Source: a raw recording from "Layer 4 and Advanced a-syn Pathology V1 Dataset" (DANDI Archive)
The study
Alpha-synuclein preformed fibrils, which seed Lewy-like aggregates, were injected into mouse primary visual cortex (V1), and neuronal calcium was imaged there in living mice: layer 4 at 3-6 months after injection, and other mice at an advanced stage. The file does not say whether this mouse received fibrils or was a control.

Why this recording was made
It is one of many runs in the collection, a spontaneous activity run 3 months after injection, and was not picked for what it shows. Two-photon imaging of a live Scnn1a-Cre:GCaMP8s mouse. GCaMP8s, targeted mainly to layer 4 excitatory neurons, brightens when they fire; it does not label aggregates. Left: fluorescence at fixed contrast. Right: the same field as rise above each pixel's 30th percentile in this clip, black 0% to white +79%; fine speckle is noise and embossed edges are tissue motion. The clip covers 59.6 s in 150 frames, each averaging 4 raw frames taken at 10 per second, so brief events are blunted. Frames were rigidly aligned and smoothed; bleaching is uncorrected. Scale not recorded; the picture may be rotated or mirrored.

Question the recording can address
Which cells change in brightness during the run, when, and are the changes separate or shared across the field?

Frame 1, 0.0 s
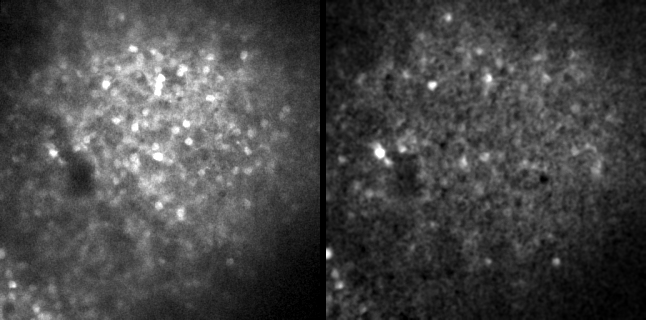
These are mainly layer 4 excitatory neurons in the primary visual cortex of a living mouse. In the healthy circuit, layer 4 receives visual input from the thalamus and relays it within its own layer and to layers above. When a neuron spikes, calcium enters through voltage-gated channels and GCaMP8s brightens, then dims as calcium is pumped out or buffered. This run asks how that activity is organised without a designed stimulus: as separate cells, or as rises shared across the field. Seeded alpha-synuclein could alter excitability or synapses, but this mouse's treatment is not given and aggregates are unlabelled.

The population is now sparsely active. Many somata are visible in a dense patch amid diffuse fluorescence, probably neuropil plus out-of-focus cells, yet only a few stand well above their own baselines: a neuron beside the dark gap (probably a blood vessel), two in the upper patch, and several at the lower corner. Many bright somata barely stand out in the rise map, so their brightness may reflect indicator level or steady calcium. One dark soma-sized spot sits at or below its baseline. The faint field-wide elevation could be shared neuropil activity or fluorescence not yet bleached; one frame cannot tell.

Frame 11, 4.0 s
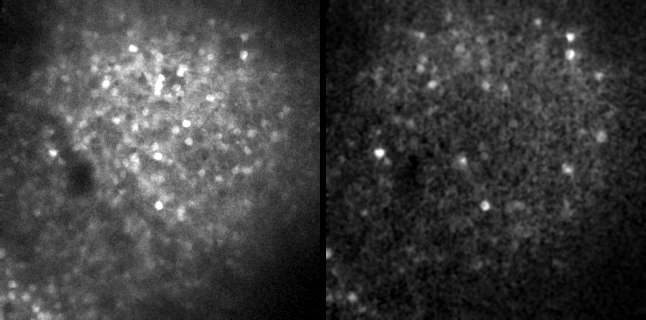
Layer 4 firing passes between small, changing sets of neurons rather than lifting all cells together. The neuron beside the dark gap stays elevated throughout, which at GCaMP8s speed suggests repeated spiking rather than one slowly clearing transient. A bright upper-patch neuron peaks early and then declines as calcium is cleared faster than it enters. A mid-patch cell is active around 2.0-2.8 s, then fades. In the single step from 3.6 to 4.0 s two neighbours at the patch's upper edge brighten together, while a neuron at its lower end, already moderately raised, becomes stronger. The pair may share input or connections, but one coincidence cannot show that.

The dark spot noted earlier is probably a neuron that had been quieter than usual: it is above its baseline by 2.8 s, peaks at 3.2 s, then falls back. The diffuse signal peaks slightly at 3.2 s and is weaker at 4.0 s, perhaps reflecting less neuropil activity, although a change in focus or light could contribute; tissue motion at 2.8 s makes small changes there unreliable.

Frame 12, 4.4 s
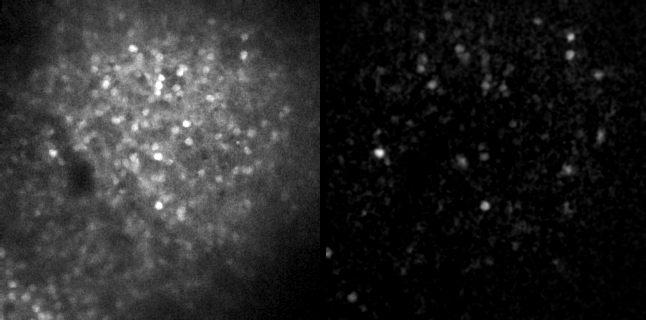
The shared part of the signal falls away across almost the whole field within 0.4 s, while individual neurons remain elevated. This is far too quick for bleaching, so bleaching cannot explain this drop. Dim neuropil, bright somata and the light within the dark gap all lose a similar share, about 11-15%. A lull in neuropil calcium alone would cost quiet, bright somata a smaller share, so a change in excitation or light collection now fits better. A lull that scaled somata and neuropil together remains possible, since GCaMP8s can dim within a few hundred milliseconds. The somata neither blur nor visibly shift in this step, which gives movement no direct support, although a small change in depth cannot be excluded.

The neuron beside the dark gap keeps most of its own rise, consistent with continued spiking. The upper-edge pair dims together, but part of that loss is the shared change, so it is weak evidence that both stopped firing. Two adjacent mid-patch somata and several upper-patch cells now stand out mainly because their surroundings darkened, not because they clearly fired anew.

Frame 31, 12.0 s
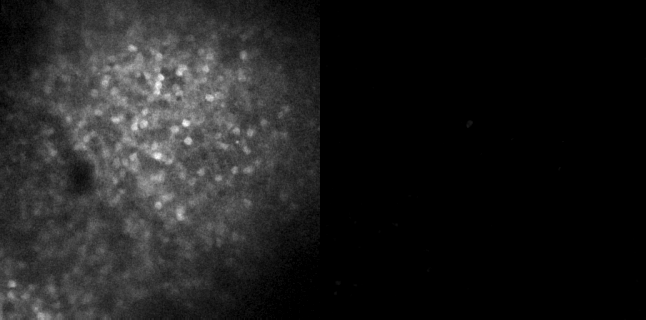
The neurons that had been firing have quietened, while the shared signal rises and falls largely independently of them. The cell beside the dark gap loses most of its rise by 5.6 s and is barely raised at 6.8 s. The upper-edge pair and the lower-patch neuron also fade. These somata have dimmed in the direct fluorescence too, consistent with spiking slowing or stopping and calcium being cleared.

A diffuse rise then spreads across the field at 8.0 s, strengthens by 9.6 s with only a few somata weakly above it, and is gone by 10.8 s. This reversal argues against bleaching as its cause. Pooled neuropil activity, perhaps linked to arousal, could produce it, but so could axial brain movement or fluctuating excitation; its near-uniformity keeps these open.

At 12.0 s one mid-patch neuron is faintly raised. The others sit near or below their baselines, which need not mean silence, since the rise map hides falls and a low shared signal can mask weak firing.

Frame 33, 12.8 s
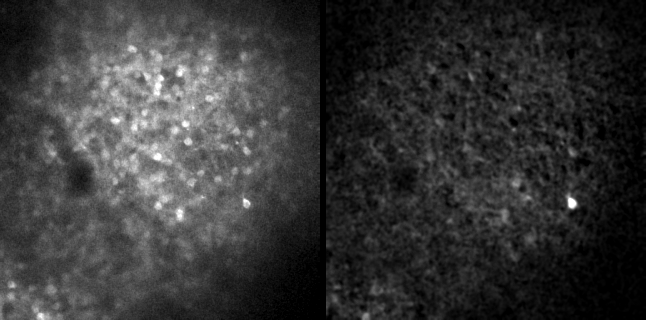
One neuron at the patch's lateral edge departs sharply from the rest of the population, while a weak rise spreads across the field. Its soma was faint at 12.0 s and not clearly raised at 12.4 s, but by 12.8 s it reaches the top of the rise scale. A burst of spikes letting in calcium would produce this within one 0.4 s step at GCaMP8s speed. Its neighbours do not match it, so any burst is largely its own.

The tissue has probably also shifted in depth: several somata lose definition, small bright points appear elsewhere, and dark soma-sized spots now pit the rise map. Some of the neuron's jump could therefore be a brighter part of it, or another cell, entering focus; whether it decays in place will help decide.

The diffuse rise starts faintly at 12.4 s and could combine neuropil activity with this shift. A light change is also possible: in direct fluorescence the dark gap brightens at least as much in proportion as the tissue around it, about 38% against 32% from 12.0 to 12.8 s, and only looks weaker in the rise map because dim areas are damped there.

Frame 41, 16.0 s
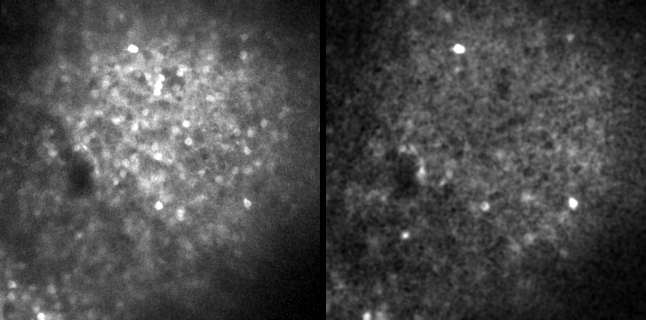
Layer 4 neurons fire in a staggered sequence, each with its own time course, over a fluctuating shared signal. The lateral-edge cell stays near maximum to 14.4 s and dims in place through 15.6 s, which favours a real calcium rise over the earlier focus explanation. Its persistence suggests several spikes or continued firing, since GCaMP8s decays faster after a single one. A nearby cell toward the patch centre joins at 13.2 s but fades by 15.6 s, while a neuron outside the patch, below the dark gap, rises by 14.0 s and outlasts it.

An upper-edge neuron is modestly raised by 15.2 s and jumps to the top of the scale at 16.0 s, probably a new burst. The lateral-edge cell also brightens again, but the diffuse signal rises with it, so renewed firing is less certain. That diffuse signal has risen and fallen repeatedly; neuropil activity, movement or a light change could contribute. The bright spot on the patch-side rim of the dark gap has grown since 15.2 s into a soma with a short process, so it is probably a neuron starting to fire, although displaced tissue at the vessel edge could add to it.

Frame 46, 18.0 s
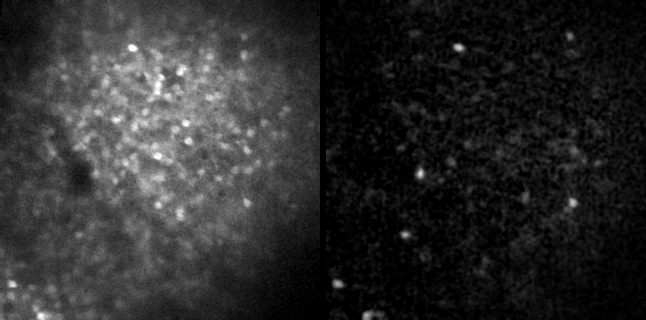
Several layer 4 neurons keep their own calcium signals while the shared signal drains away around them. The upper-edge neuron stays at the top of the scale to about 17.2 s and then dims, consistent with its burst ending or slowing and calcium being cleared. The neuron on the patch side of the dark gap sharpens into a compact, strong rise at 16.4 s and holds it to 17.6 s, with a short process visible, so it is firing. It lies across the gap from the neuron active at 0-4 s and is a different cell. A lower-corner neuron joins by 16.8 s, and the lateral-edge cell stays high until 17.6 s, suggesting continued spiking.

The diffuse signal weakens slowly, then collapses from 17.6 to 18.0 s, repeating the pattern at 4.4 s. Across this decline bright and dim tissue dim in similar proportion, so a light change fits at least as well as a neuropil lull or axial movement. The lateral-edge and gap-side cells dim in that same step, so their losses need not mean that both stopped firing. The neuron below the gap and the lower-corner cell remain distinct, so somatic activity does not simply follow the shared signal.

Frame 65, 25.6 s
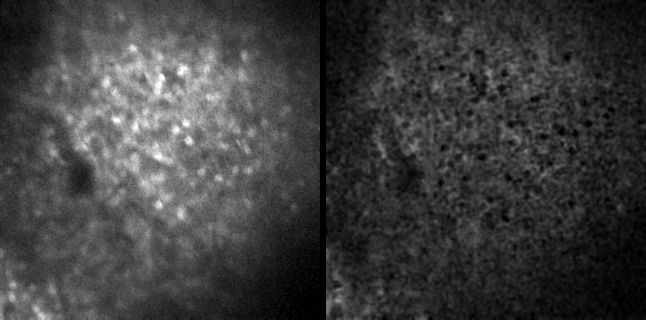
Layer 4's shared signal flares briefly, sinks to a field-wide low, then returns without a matching rise in most somata. It jumps by a quarter or more between 18.8 and 19.6 s and is gone again by 20.4 s, in similar proportion in bright and dim tissue, so a light change or slight movement could explain it as well as neuropil calcium. The patch-side gap neuron fades markedly by 19.2 s and is barely raised by 20.4 s, while the upper-edge and lateral-edge neurons decline more slowly. This staggered loss fits each cell slowing or stopping its spiking and clearing calcium on its own schedule. A different lower-corner neuron stands out from 19.6 s and is still visible at 20.4 s, so activity still shifts between cells. By 23.2 s almost the whole field is at or below baseline, which can hide weak firing and does not prove silence.

A diffuse rise appears by 24.4 s and strengthens by 25.6 s, so bleaching cannot explain it. Somata have now blurred and many soma-sized spots fail to rise, as at 12.8 s. Axial tissue movement is therefore probably a large contributor, perhaps as the mouse moves. Arousal-linked neuropil activity could accompany it, but this frame cannot separate them.

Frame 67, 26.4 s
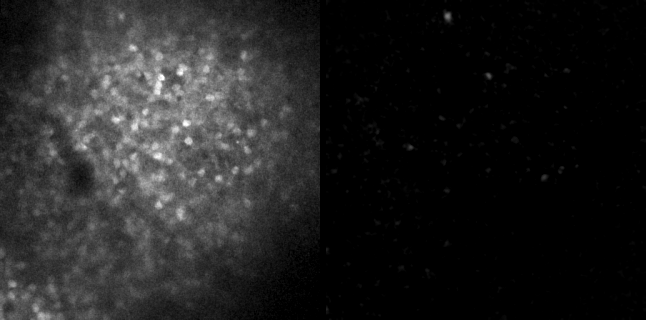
The tissue settles back into focus first, and the shared signal collapses afterwards. By 26.0 s the somata are sharp again and most soma-sized pits have filled in, which supports my view that axial movement caused much of the blurred pattern at 25.6 s. Yet a weaker diffuse rise remains at 26.0 s and disappears only by 26.4 s, with little further sharpening. Visible defocus therefore does not account for all of it. Pooled neuropil calcium clearing within a few hundred milliseconds could explain the remainder, but bright and dim tissue lose a similar share, about 12-15%, so an excitation or light-collection change fits at least as well.

As the haze clears, a few scattered neurons stand out: one beyond the patch's upper edge, one in the upper patch, one beside the dark gap and one toward the lateral side. They persist in place to 26.4 s, though all but the outermost are weaker, consistent with separate modest firing. The outermost was already raised above the haze by 24.8 s, and blur may have hidden when the others began, so their appearance together does not show synchronous spiking.

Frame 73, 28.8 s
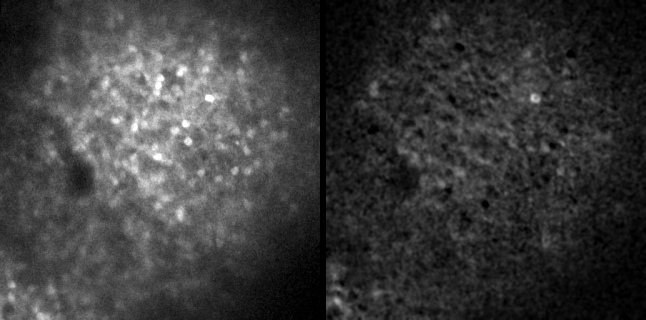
The layer 4 field drops into another low, then the shared signal returns within 0.4 s and one neuron rises far above it. The outermost neuron from 26.4 s outlasts the others but has nearly faded by 27.2 s, consistent with its firing ending and calcium being cleared. From 27.2 to 28.0 s almost nothing exceeds baseline, which again could hide weak firing.

At 28.4 s the diffuse signal jumps as somata smear and fail to rise with it, so tissue movement probably contributes. By 28.8 s many of these pits have filled in, yet the diffuse rise is stronger. Growth during partial refocusing makes neuropil calcium a plausible addition, though a remaining depth shift or an excitation change could still account for it.

A neuron in the lateral upper patch brightens sharply at 28.8 s, probably through a burst of its own. Its ring shape fits cytosolic GCaMP8s around a dimmer nucleus, which favours a real cell signal, but movement means its persistence must be checked.

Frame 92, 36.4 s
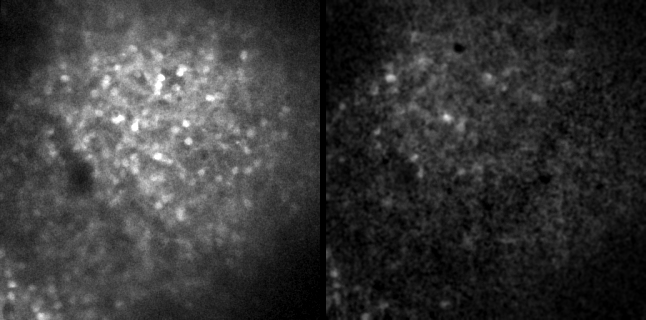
One layer 4 neuron completes a burst of its own, then activity passes to other cells. The lateral upper-patch neuron reaches the top of the scale by 29.2 s, just as the shared signal falls sharply, and holds it to 30.0 s. It then fades in place over about 5 s, so this is a real calcium rise, probably a burst followed by dwindling spiking. Its soma looks filled once the tissue is sharp, so the ring at 28.8 s was probably partly defocus, not clear evidence of a dim nucleus.

A neuron lower in the patch is active by 31.2 s and stays raised to 35.2 s. A lower-corner neuron peaks near 33.2 s and declines steadily, while the shared signal keeps swinging up and down and is strongest again at 36.0 s, so the two are not locked.

By 36.4 s a mid-patch neuron and its neighbour brighten, and a patch-edge cell already weakly raised strengthens. The diffuse rise is now concentrated in the gap-side upper patch while somata stay fairly sharp. This favours local neuropil or out-of-focus cell activity over uniform excitation change, though slight tissue tilt remains possible.

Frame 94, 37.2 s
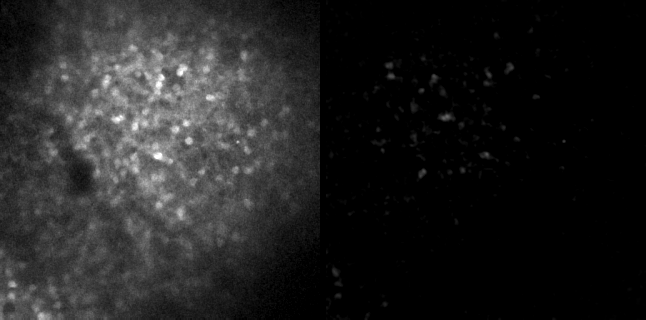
The shared signal drains from layer 4 in two unequal steps, leaving only weak rises in scattered neurons. By 36.8 s it has thinned most on the lateral side but lingers over the upper patch, which fits local neuropil or out-of-focus activity there. By 37.2 s it is gone everywhere, so local activity cannot explain the whole collapse. In that last step the direct fluorescence falls by about a tenth almost evenly across the field. Somata slip sideways slightly but do not soften, so visible defocus does not account for the drop. A change in excitation or light collection fits its evenness, although a neuropil lull or a small depth shift remains possible.

The mid-patch neuron and the patch-edge cell hold much of their rise at 36.8 s, then weaken sharply with the field. Both persist in place, so some calcium of their own probably remains, but the timing cannot show that either stopped firing. A neuron in the upper patch, faintly raised at 36.8 s, and one near the dark gap also stay visible. These and the many other faint spots at 37.2 s stand out mainly because the haze has cleared, and do not show a new synchronous burst.

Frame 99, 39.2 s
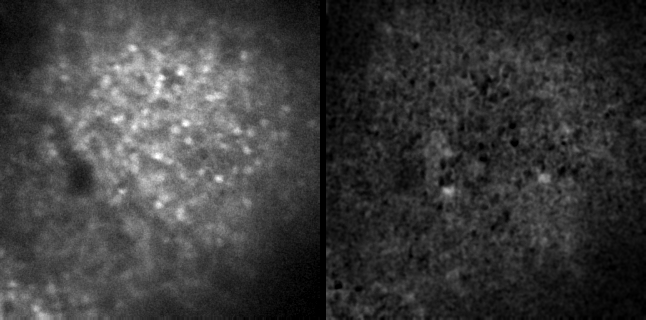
Layer 4 drops to another low, then the shared signal returns slowly before jumping. The scattered neurons left at 37.2 s have almost vanished by 37.6 s, consistent with weak firing ending, though some may be hidden. From 38.0 to 38.4 s a faint diffuse rise starts away from the upper lateral patch while somata stay fairly sharp. Its unevenness makes neuropil calcium plausible and argues against excitation change alone.

Somata soften by 38.8 s. At 39.2 s the diffuse rise jumps while soma-sized pits open, including at a mid-patch neuron that was bright until 38.4 s and has since dimmed. Axial movement therefore probably contributes much of this last step, perhaps with arousal-linked neuropil activity.

Two neurons, one at the patch's gap-side lower edge and one in its lateral lower part, rise above the haze in that same step. Either could have burst or moved into focus, so their coincidence does not show synchronous firing; persistence once the tissue sharpens would favour real calcium rises.

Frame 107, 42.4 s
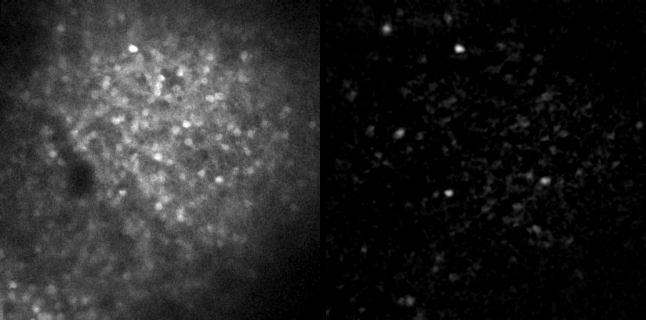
Layer 4 tissue goes through its longest displacement so far, and several neurons come out of it clearly active. From 39.6 to 41.2 s somata smear and soma-sized pits open across the patch, so axial movement, perhaps from the mouse moving, dominates this stretch. The diffuse rise strengthens from 40.4 to 40.8 s although the tissue stays defocused throughout; added neuropil calcium is plausible, but a further depth shift or a light change could also contribute.

The two neurons flagged at 39.2 s persist in place once somata sharpen at 42.0 s, which favours real calcium rises and probably repeated spiking. A cell beyond the gap-side end of the upper edge, not the outlying one of 26.4 s, and one beside the upper end of the dark gap also outlast the movement. By contrast, several lower-patch spots bright at 41.2 s fade or vanish with refocusing, so many were probably other cells or depths. The upper-edge neuron that burst at 16.0 s is intense again by 42.0 s, probably after a burst whose onset blur may have hidden.

By 42.4 s the haze is gone, again after focus returns, yet these five cells remain raised. Their activity outlasts the shared signal, but synchronous onset cannot be shown.

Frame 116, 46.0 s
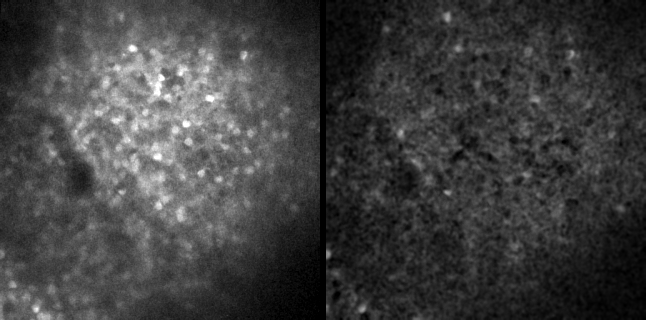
Layer 4 neurons active after the movement wind down while the shared signal runs the other way. All five drop with the field by 43.2 s but stay visible through that low, so their calcium outlasts it. The upper-edge neuron then sinks toward the haze level even as the haze grows, consistent with its burst ending and calcium being cleared. The lateral lower-patch cell is nearly lost by 46.0 s, while the gap-side lower-edge cell lasts longer.

The diffuse rise builds gradually from 44.0 to 46.0 s with most somata still recognisable, unlike the smeared jumps earlier. Growing neuropil calcium, perhaps linked to arousal, is possible, but bright and dim tissue rise by a similar share, about 13-15%, and the dark gap keeps pace in direct fluorescence, so a light change fits at least as well. Pits deepen and the field shifts by 45.6 s, so slow movement could also contribute.

A lower-corner neuron stands out from 44.8 s. At 46.0 s the outlying cell first seen near 26 s brightens beyond the upper edge, as do cells in the lateral upper patch, including the one that burst at 29.2 s. Two of the lateral cells also brighten in direct fluorescence, so new firing is probable, but persistence must be checked.

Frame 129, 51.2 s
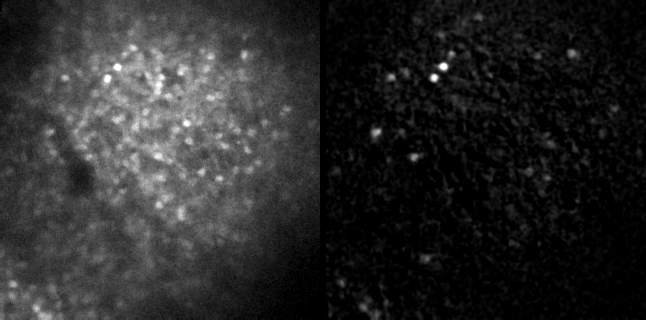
Several layer 4 neurons on the gap side of the patch become active close together, but then follow separate time courses. By 47.6 s a row of three at the upper edge, an outlying cell and a gap-side neuron are bright, and a sixth across the dark gap joins by 48.4 s. Movement embosses the tissue at 47.6 s, so synchronous onset is uncertain, but the cells persist once somata sharpen at 48.8 s, favouring real calcium rises.

Within the row, one neuron stays high while its immediate neighbour nearly fades by 48.8 s, then returns to maximum at 49.6 s, probably with a second burst. The gap-side neuron also dims and recovers by 50.4 s, whereas the outlying cell declines. A lateral lower-patch neuron peaks near 48.8 s and fades. Shared input could recruit such a group, but these divergences show individual firing.

The haze drains gradually, then collapses by 51.2 s, while the adjacent pair stays intense. Of the cells flagged at 46.0 s, one of the two lateral upper-edge neighbours active at 4.0 s persists, whereas the lateral upper-patch neuron that burst at 29.2 s sinks into the haze by about 49.6 s. The cell beyond the upper edge has nearly gone by 46.8 s, leaving its firing doubtful.

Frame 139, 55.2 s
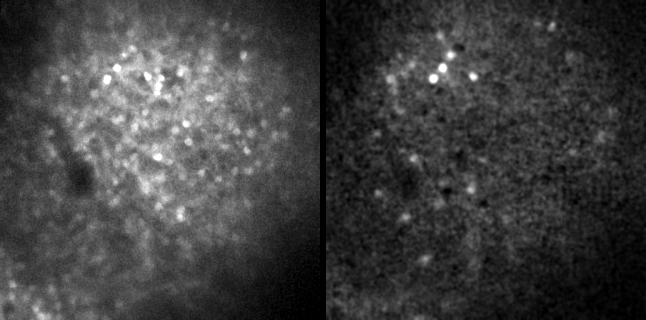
A layer 4 group at the patch's upper edge winds down through a field-wide low, then probably fires again. The adjacent pair fades together but stays the clearest rise from 52.0 to 53.2 s, consistent with spiking slowing and calcium being cleared. The shared signal is back by 54.0 s with the pair still modest. From 54.0 to 54.8 s both cells and the third in their row brighten strongly, far more than the slowly growing haze, so background alone cannot explain it. Joint recovery after an earlier burst makes shared input or connections more plausible, but one of the pair strengthens ahead of the other, so their firing is not locked.

A neuron deeper in the upper patch appears by 54.0 s, brightens in direct fluorescence too, and persists to 55.2 s, favouring a real burst; its weaker neighbour fades. The lateral upper-edge cell that had outlasted the 51.2 s collapse also sinks into the haze. Most somata stay recognisable as the haze returns, and bright and dim tissue rise by nearly the same share between 53.2 and 54.0 s. This fits a light change at least as well as neuropil calcium, while isolated pits indicate some movement.

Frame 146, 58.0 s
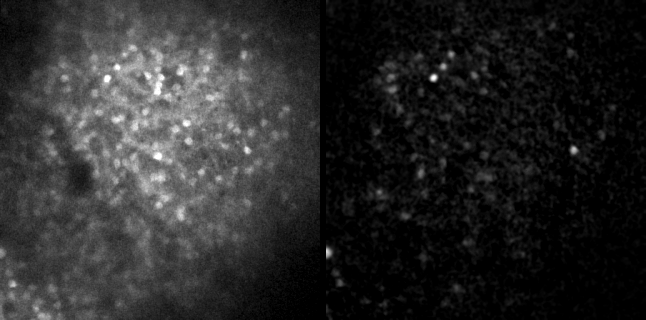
The layer 4 row at the patch's upper edge now separates, because its three neurons lose calcium at different times. All three are near maximum at 55.2 s, but the middle and outer cells weaken from 56.8 s and are clearly dimmer by 58.0 s. The gap-side member stays intense through two falls of the haze, suggesting continued spiking. Shared input may have recruited the row, but it does not hold it together. The deeper upper-patch neuron dims from 56.0 s as the haze grows and is only weakly raised from 56.8 s, so its own calcium is clearing, consistent with a brief burst.

New activity appears elsewhere. A lateral neuron emerges by 56.0 s, dips with the field, then strengthens to 57.6 s and persists, favouring renewed firing. A cell at the lower-corner border brightens from 57.2 s in direct fluorescence too, probably a burst, although tissue shift could have carried it into view.

The haze falls by 56.8 s, partly recovers, and collapses by 58.0 s with somata still sharp. Bright and dim tissue lose the same tenth of their light in that last step, so visible defocus explains it poorly and an excitation or light-collection change fits best; a neuropil lull remains possible.

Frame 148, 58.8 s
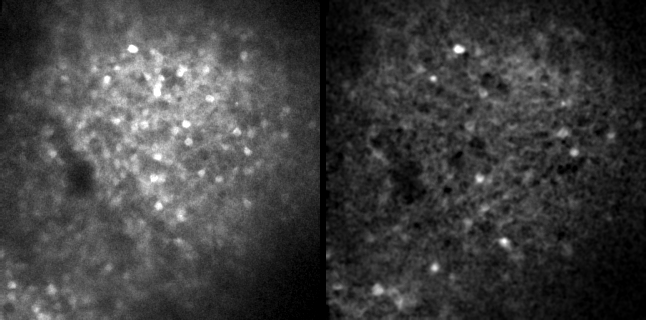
Layer 4 is displaced first, then the shared signal jumps as a new set of cells rises together. At 58.4 s somata smear while the field stays low. By 58.8 s the haze has returned and soma-sized pits have opened although many somata are sharp again, so a depth shift probably contributes, perhaps with neuropil calcium or a light change; the dark gap brightens in proportion with the tissue.

A neuron just beyond the upper-edge row reaches the top of the scale at 58.8 s and brightens strongly in direct fluorescence. It lies at the site of the upper-edge neuron that was intense at 16.0 and 42.0 s, and the row's gap-side member stays in place though weaker, so this is probably that neuron bursting again, not the row moving sideways. Cells in the lower patch, below it and in the lower corner also rise. None stood out in the sharp tissue at 58.0 s, so the group rose within 0.8 s. This fits near-synchronous firing, although a persistent depth shift could also have revealed them.

The lateral neuron persists, supporting a real calcium rise. The lower-corner border cell fades during the movement and is not restored by refocusing at 58.8 s, so its burst may simply have ended; displacement at the border remains possible.

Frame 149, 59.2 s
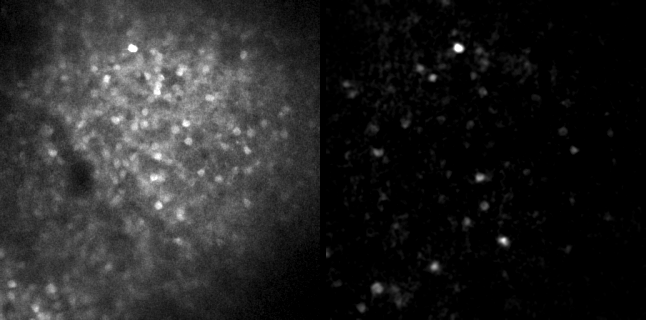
Layer 4 loses its shared signal within one 0.4 s step, while the neurons that stood out at 58.8 s mostly stay raised. Soma-sized pits fill in and somata become compact as the haze goes, so this time refocusing and collapse coincide. A returning depth shift probably contributes to the drop, but bright and dim tissue lose a similar share, 15-19%, so a light change or a neuropil lull could add to it.

The neuron just beyond the upper-edge row holds the top of the scale in place and stays intense in direct fluorescence, supporting a real burst and probably continued spiking. Cells in the lower patch, below it and in the lower corner also persist, which favours calcium rises over passing focus effects, though their exact onset remains uncertain. Two lateral neurons dim with the field but stay faintly visible, so their loss need not mean that firing stopped. The neuron beside the dark gap that was active at 0-4 s is clearly brighter than at 58.0 s under a similarly low haze, so it has probably fired again; many fainter somata are probably only unmasked by the lost haze.

Individual somatic activity again outlasts the shared signal.

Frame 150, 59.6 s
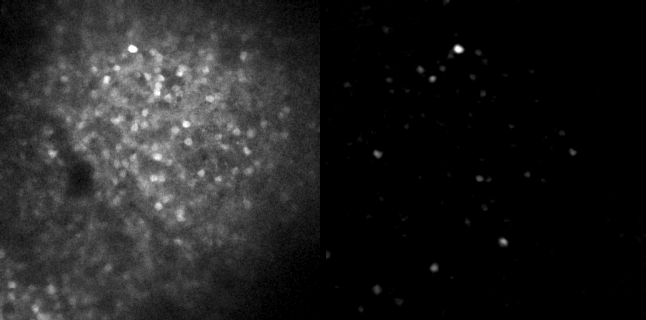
Layer 4 ends the run in another low of the shared signal, with a few neurons still holding calcium of their own. The last faint haze disappears as bright and dim tissue both lose about 7%, with no measurable further refocusing. This small step therefore fits a change in light or shared calcium better than continued movement.

The neuron just beyond the upper-edge row stays at the top of the scale, which suggests spiking has continued or only just ended. The neuron beside the dark gap falls little more than the field, while cells in the lower patch, below it and in the lower corner dim in place. These unequal losses fit calcium clearing at different rates on top of a common background drop, but one 0.4 s step cannot show which cells stopped firing. A faint lateral-patch soma is probably unmasked rather than newly active.

Across the run, somatic rises were mostly separate and staggered, over a shared signal that movement, and probably changes in light, often contaminated. With treatment unknown, none of this can be attributed to alpha-synuclein.

